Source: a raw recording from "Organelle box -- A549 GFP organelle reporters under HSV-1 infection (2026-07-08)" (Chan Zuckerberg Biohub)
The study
Live A549 human lung adenocarcinoma cells, each well carrying one GFP organelle marker, are left uninfected or given mCherry-tagged herpes simplex virus 1 (HSV-1) at MOI 3, and imaged on a spinning-disk confocal.

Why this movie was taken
It is one of 32 infected fields (wells B2, C2) with this marker, alongside 18 uninfected fields (A2, D2); nobody chose it for what it shows. Top left: GFP-TOMM20, mitochondrial outer membrane, a maximum projection that may not span the cells' whole depth. Top right: label-free phase, one plane. Bottom left: the virus's mCherry, which fills infected cells, one plane. Bottom right: Hoechst (DNA), one plane. Seven frames, at 0, 3, 6, 9, 12, 15 and 18 h after virus was added; 0.351 µm per pixel. Cells can move, divide or detach unseen between frames. Fluorescence is shown at gamma 0.7 with fixed contrast, and the brightest parts can saturate. Bleaching, drift and focus are uncorrected. Fields of one well may overlap and are not independent replicates.

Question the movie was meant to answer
Over 18 h after virus is added, do the mitochondria, cell shape, viral mCherry signal and nuclei change, and if so when and in which cells, compared with uninfected fields?

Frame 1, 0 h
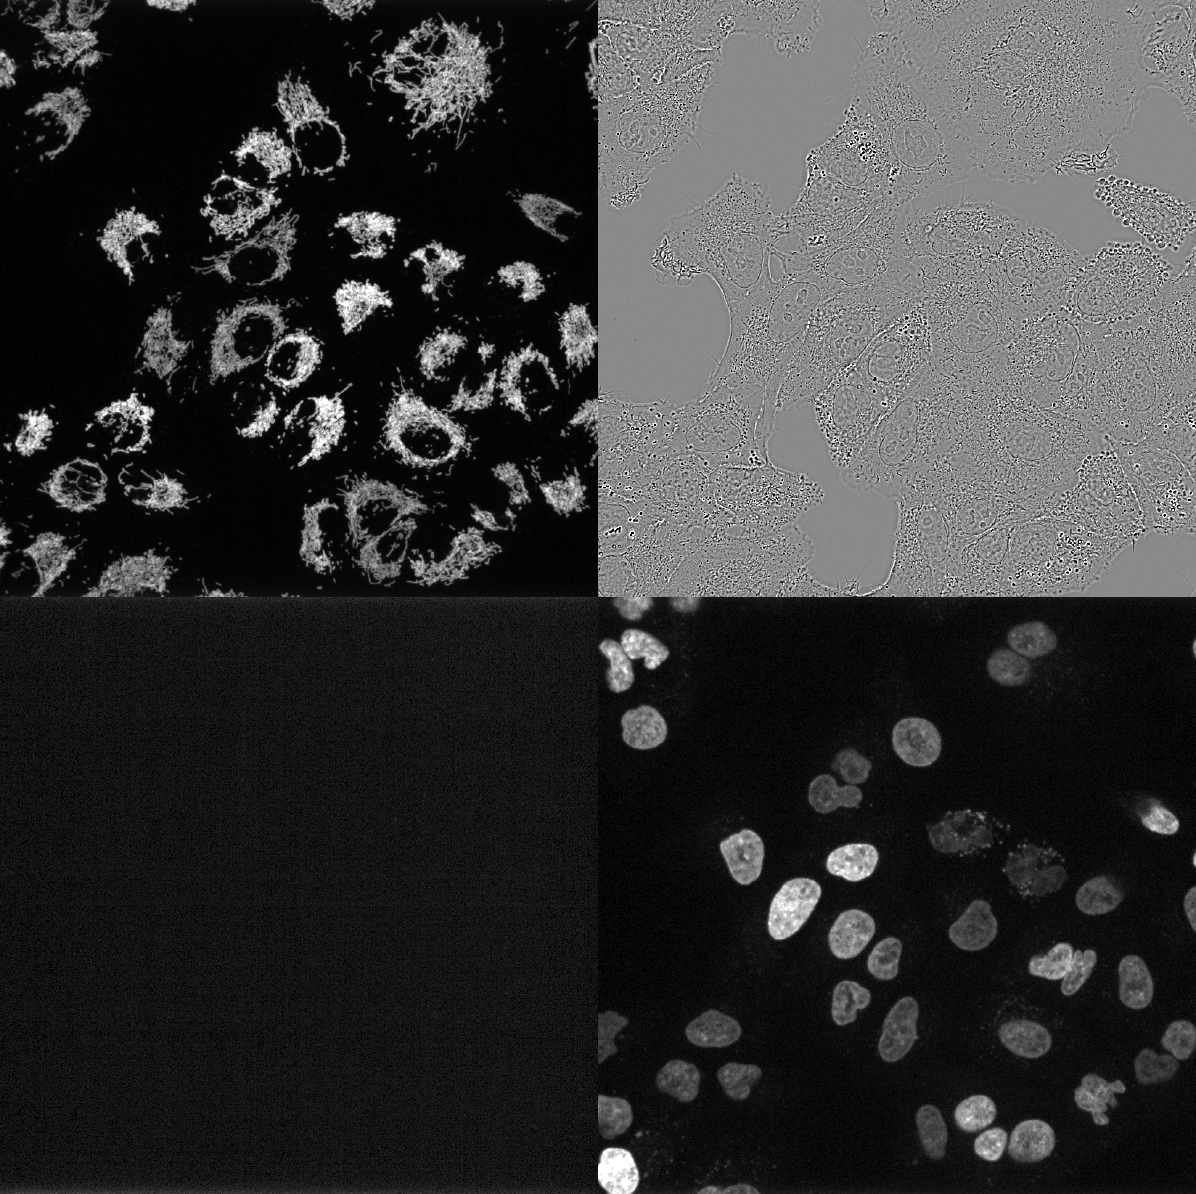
These A549 cells, a lung adenocarcinoma line, are at the start of a contest over their nuclei and metabolism. HSV-1 fuses with a host cell, its capsid rides microtubules to a nuclear pore, and the viral DNA is transcribed and replicated inside the nucleus; mCherry made from that genome will report viral gene expression, not entry. TOMM20, part of the import gate in the mitochondrial outer membrane, traces organelles that supply ATP, buffer calcium and host antiviral and death signalling, so the movie can show whether their network changes as infection proceeds.

At 0 h no cell shows mCherry above background, as expected before viral genes have been expressed. Most cells are flat and spread in a patchy sheet with open gaps. Their mitochondria form dense networks around the nucleus, often massed on one side, while one large cell with two apparent nuclei sends long tubules outward.

The population is already uneven: some nuclei are lobed or indented, two dim ones are surrounded by Hoechst-positive specks of uncertain origin, and a few cells are granular or beaded at their margins. Such features are common in aneuploid cancer lines or stressed cells, and this early they are probably not viral effects. They are the baseline for judging later change.

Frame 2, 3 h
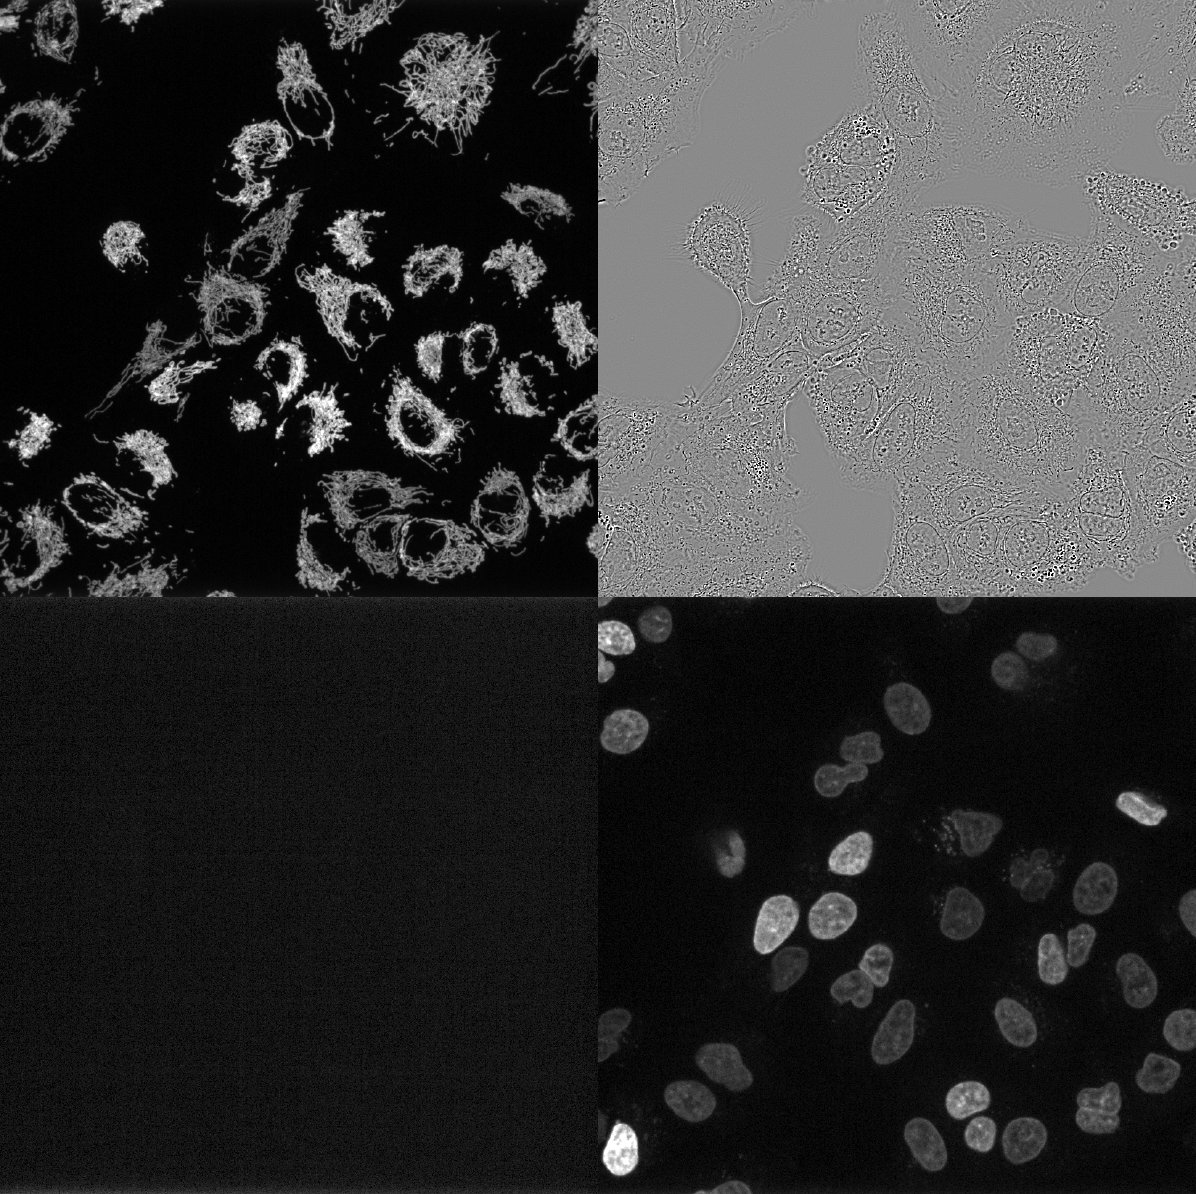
The mitochondria have become more tubular before any cell reports viral gene expression. In many cells, TOMM20 outlines that were short and clumped at 0 h are now longer, separable threads, clearest in the group of cells at the lower edge of the sheet and in cells beside the central gap; across the field, the average connected piece lengthens by about a third. This suggests that fusion now outweighs fission. The uninfected fields checked do not show a comparable lengthening over the same three hours, so an early effect of infection is more likely than recovery from handling, although a difference between wells remains possible. Elongated, branched mitochondria have been reported in other HSV-1-infected cell lines (PMC9262197).

mCherry remains at background. That does not mean virus is absent: entry and immediate-early transcription can precede detectable, mature reporter.

One cell at the sheet's free margin has pulled in its broad lamella, leaving fine retraction fibres and a narrow tether to its neighbours, with its mitochondria packed into a compact cluster. Ordinary motility, stress or early infection could explain this. Other cells have shifted but mostly remain spread, and their nuclei show no consistent change of shape; the Hoechst-positive specks persist.

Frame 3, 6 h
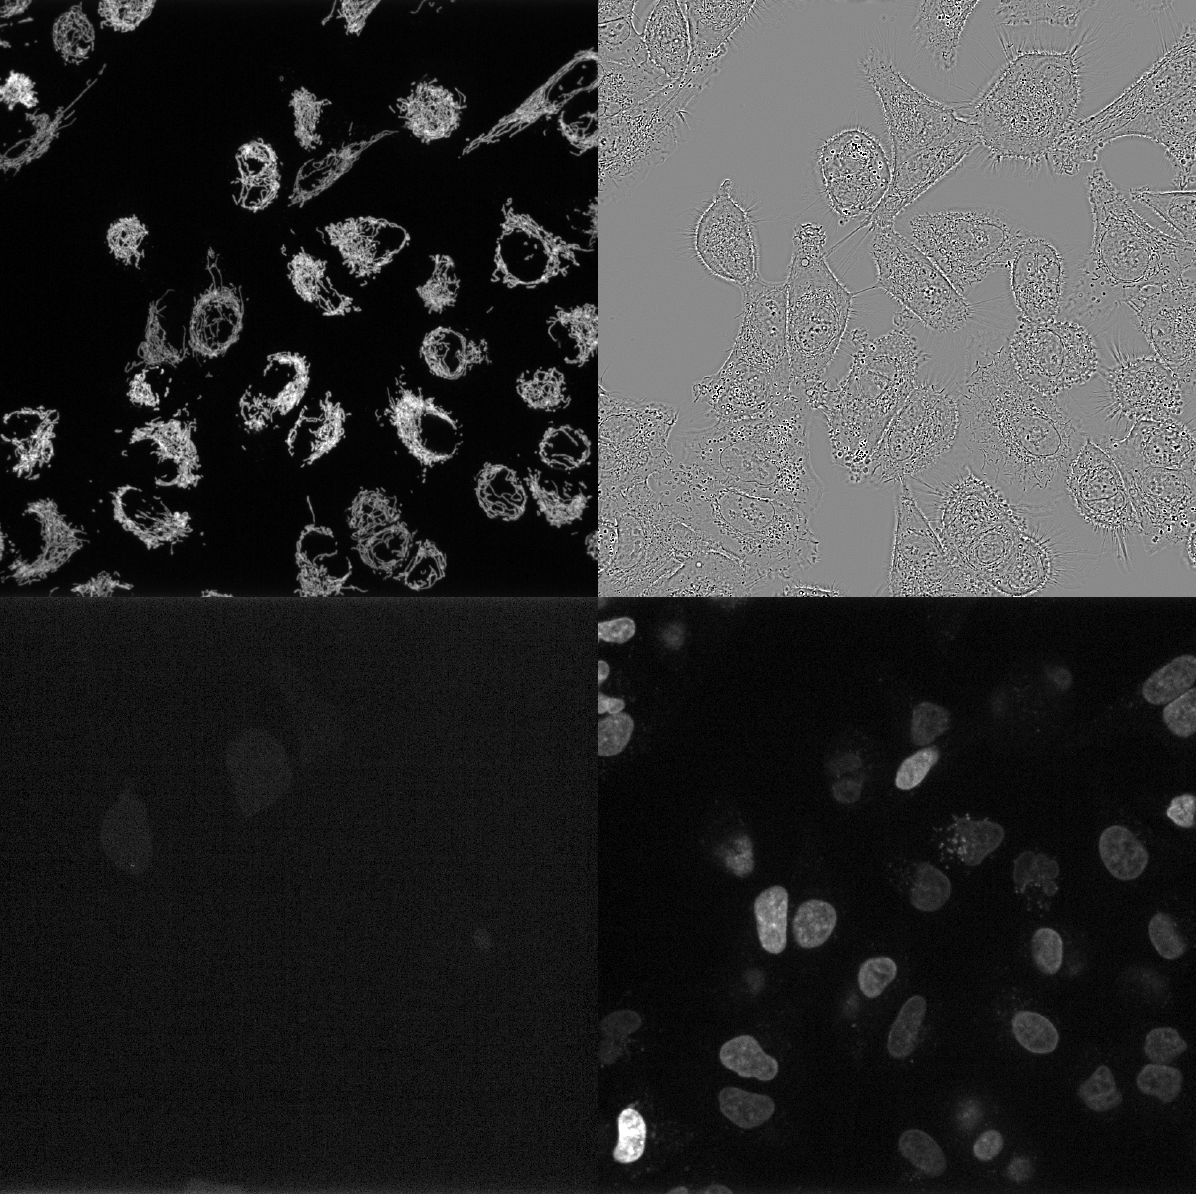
Viral gene expression is now reaching the reporter: mCherry faintly fills the tethered cell at the free margin and a rounded cell with two nuclei, with a weaker trace in the angular cell beside it and hints elsewhere. The tethered cell retracted before its reporter appeared, so early infection is a likely cause.

Retraction has spread well beyond the reporting cells. Many pull in their lamellae, leaving spiky retraction fibres and wider gaps, probably as adhesions weaken and actomyosin tension draws them inward. The cells now cover about 73% of the field, down from 81% at 0 h, whereas uninfected sheets imaged the same way expanded. Imaging stress alone is therefore an unlikely cause; infection below the reporter's detection limit fits better. Some cells on the left remain spread.

Mitochondria condense with their cells, from broad networks into cages around the nucleus, notably in the large binucleate cell and the group at the lower edge. They remain long and tubular, so this is repositioning rather than fragmentation. Several nuclei blur and dim, probably because thickening cells lift them out of the Hoechst plane; uninfected nuclei also fade, so bleaching contributes, and DNA loss is not shown.

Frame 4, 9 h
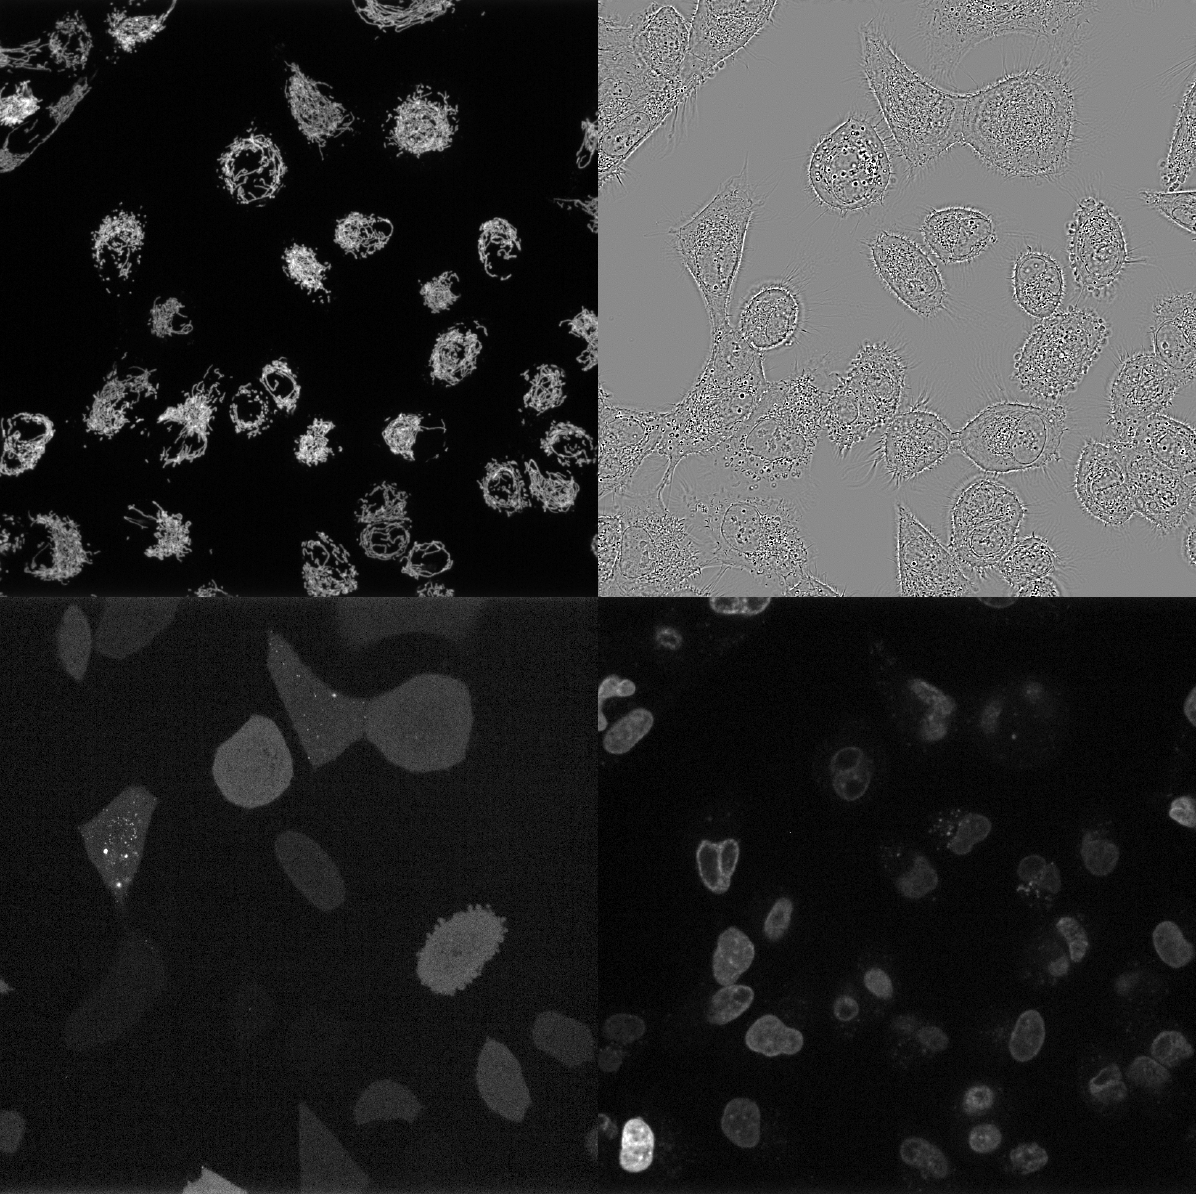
Viral gene expression is now widespread but unsynchronised: mCherry fills more than a dozen cells at very different levels, probably reflecting differences in genome dose and how soon each cell began transcribing it. Onsets more than 3 h apart are known even when HSV-1 infection is deliberately synchronised (PMC5671993). The tethered cell, brighter and now with reporter puncta (perhaps aggregates or lysosomal protein), has spread again, so its retraction was reversible.

The population goes the other way: cell cover falls from about 73% to 63% of the field, while uninfected sheets keep filling in. Rounding and reporter remain poorly matched. Several compact ovals near the central gap lack mCherry, while some angular, spread cells express it, so shape alone does not mark reporter expression.

In the tethered cell, mitochondria break from packed threads into scattered short pieces, suggesting fission now outweighs fusion there. Yet its bright rounded neighbour keeps long tubules, and a cell with little reporter has fragmented, so viral expression does not predict fission.

Hoechst now forms a bright rim and cleft in the tethered cell's nucleus, which was a single solid body at 0 h. Replication compartments in HSV-1 are known to push host chromatin outward (PMC6832731), a plausible cause. The rounded reporter also shows two rimmed chambers, but these are probably the two nuclei it already had at 0-3 h, now pressed together.

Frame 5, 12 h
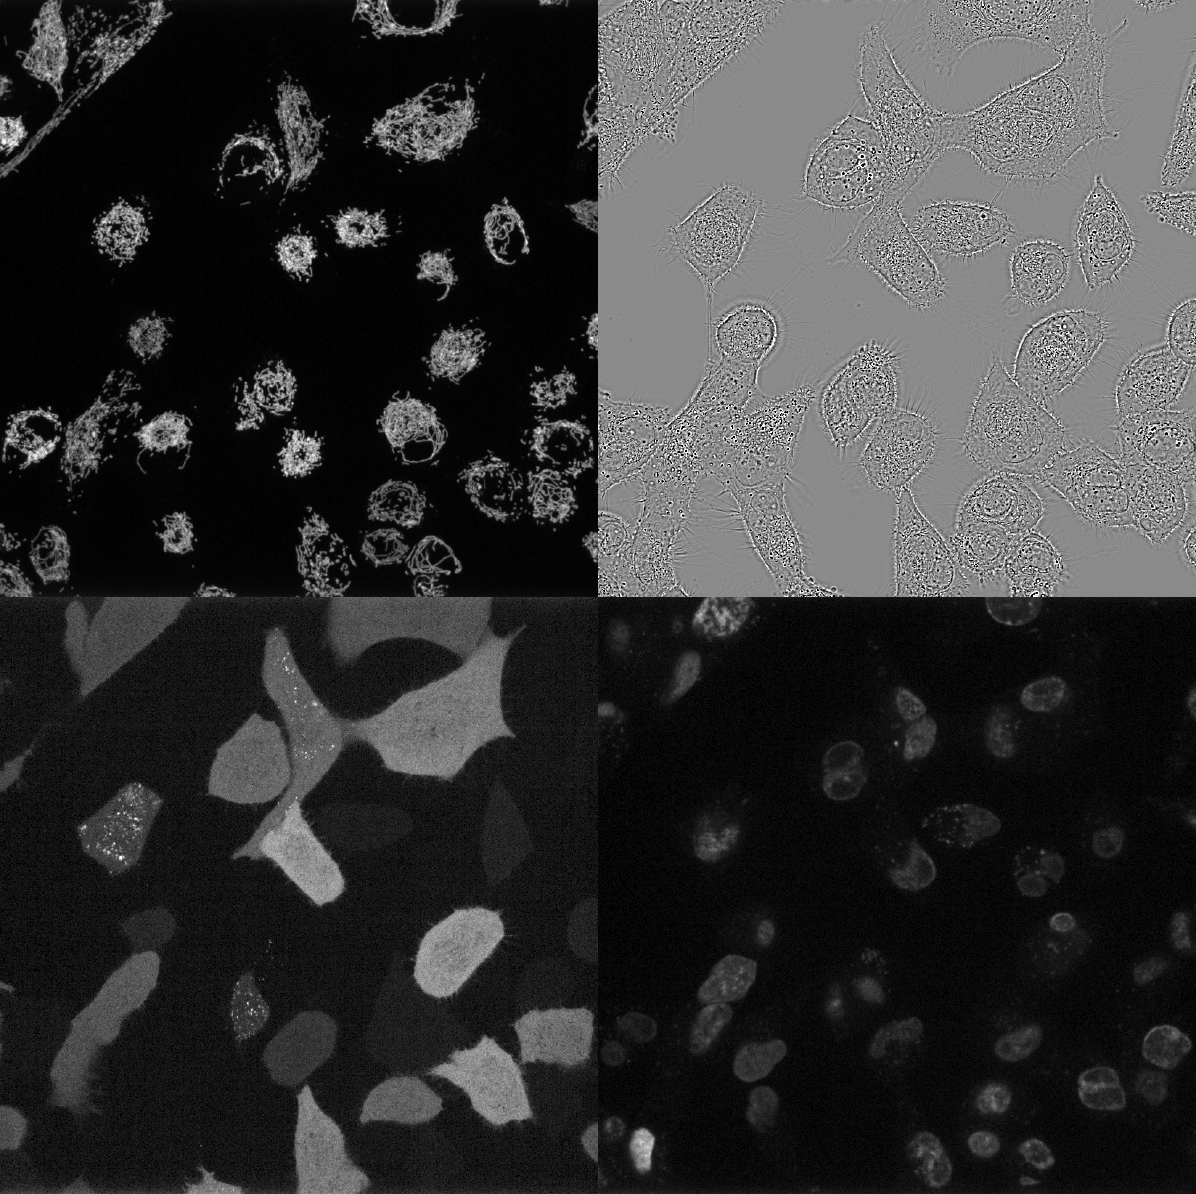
Viral gene expression accelerates, but at a different pace in each cell. An oval cell in the central gap, faint in mCherry at 9 h, rises roughly tenfold and now outshines the early rounded reporter, which has risen only about 1.5-fold, while other cells are only now emerging from background. Reporter onset therefore does not set later output; genome dose or host restraint might. In the tethered cell, puncta are about as numerous as at 9 h but spread more widely, and punctate and diffuse reporter both rise by about half. Ongoing aggregation or lysosomal capture could therefore simply be keeping pace with synthesis.

Retraction has stopped advancing across the field, and in some cells it reverses even as mCherry climbs: the large binucleate cell regains pointed corners, and a scalloped bright cell smooths its margin. Adhesion and contractility thus remain adjustable in infected cells. The binucleate cell's mitochondria spread out again and its nuclei sharpen, which fits a focal-plane cause for their earlier dimming.

Mitochondria have no single fate. The tethered cell gathers short pieces around its nucleus, whereas some strong reporters keep dense networks. A few more nuclei gain Hoechst-rich rims or dividing septa, including the single oval nucleus of a wedge-shaped reporter at the lower edge, consistent with chromatin displaced by replication compartments. The tethered cell's nucleus instead turns from rimmed to mottled, perhaps because the plane now cuts it elsewhere.

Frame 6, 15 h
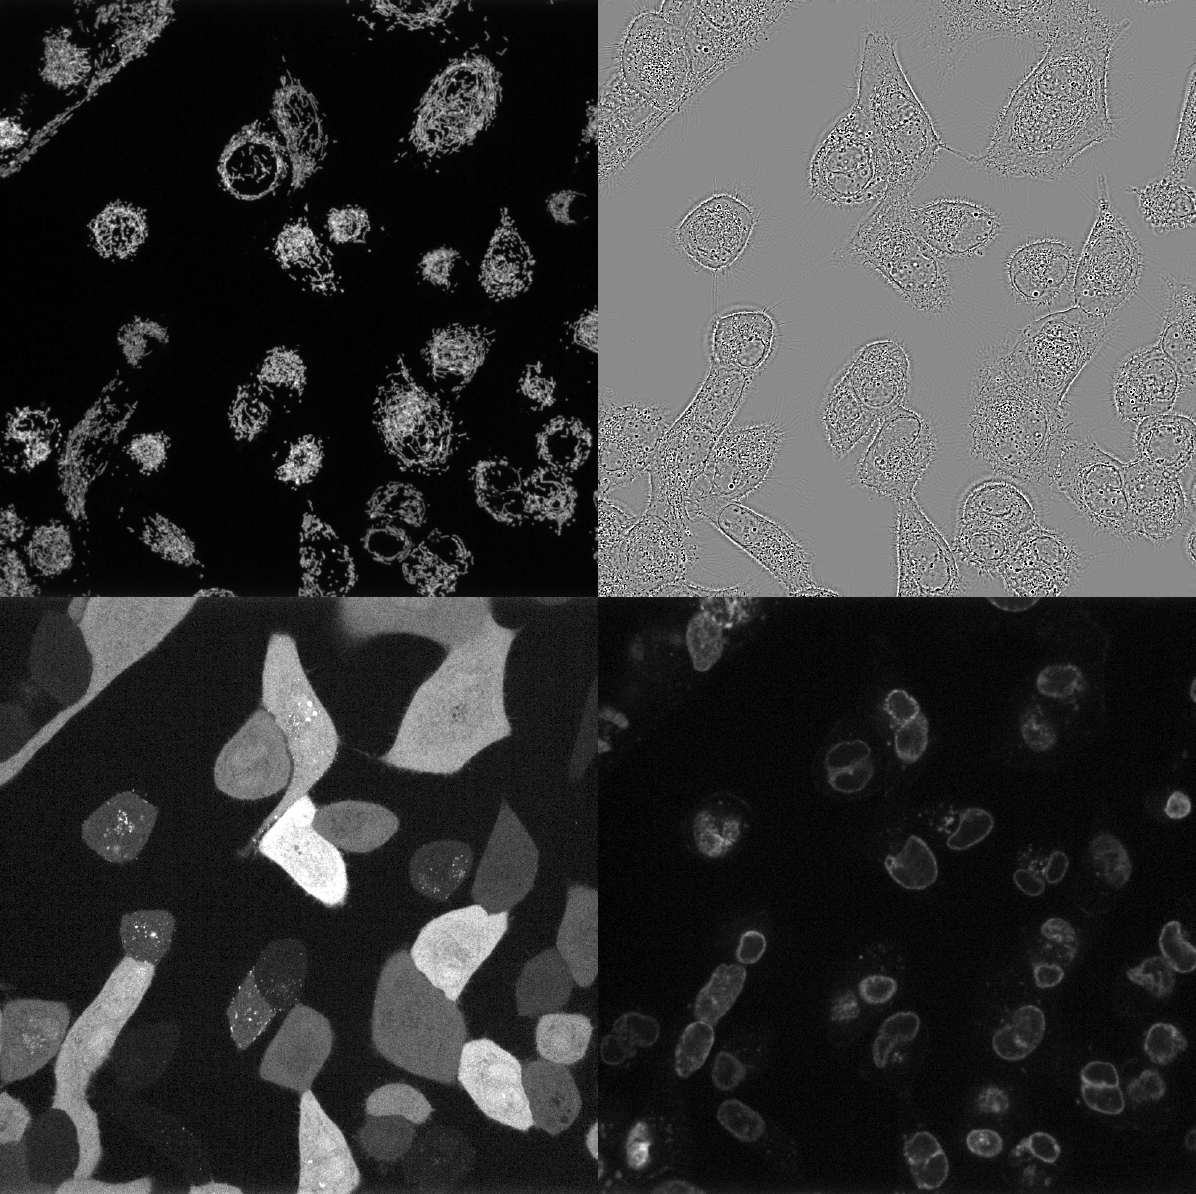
Viral gene expression has spread to nearly every cell, and late starters are catching up: the oval cell touching the brightest reporter, barely above background at 12 h, now fills with mCherry, as does the broad cell below the central gap. The tethered cell's diffuse reporter stays low, so early onset still does not predict output.

The nuclei change most consistently. Many now confine Hoechst to a thin rim around a dim interior, including the newly bright oval cell, whose nucleus was evenly textured at 12 h. About half of measurable nuclei have brighter rims than interiors, against fewer than a tenth in uninfected fields at this time. Focus can sharpen edges, but the emptied centres strengthen the case for replication compartments pressing chromatin outward.

Reporter puncta in the tethered and spindle-shaped cells gather near the nucleus, probably by inward transport of lysosomes or aggregates. The tethered cell rounds again, and the spindle cell's bridge to its large neighbour thins to a thread.

Mitochondria still diverge: the early double-nucleus reporter closes a ring around its paired nuclei, while the broad late reporter spreads its network.

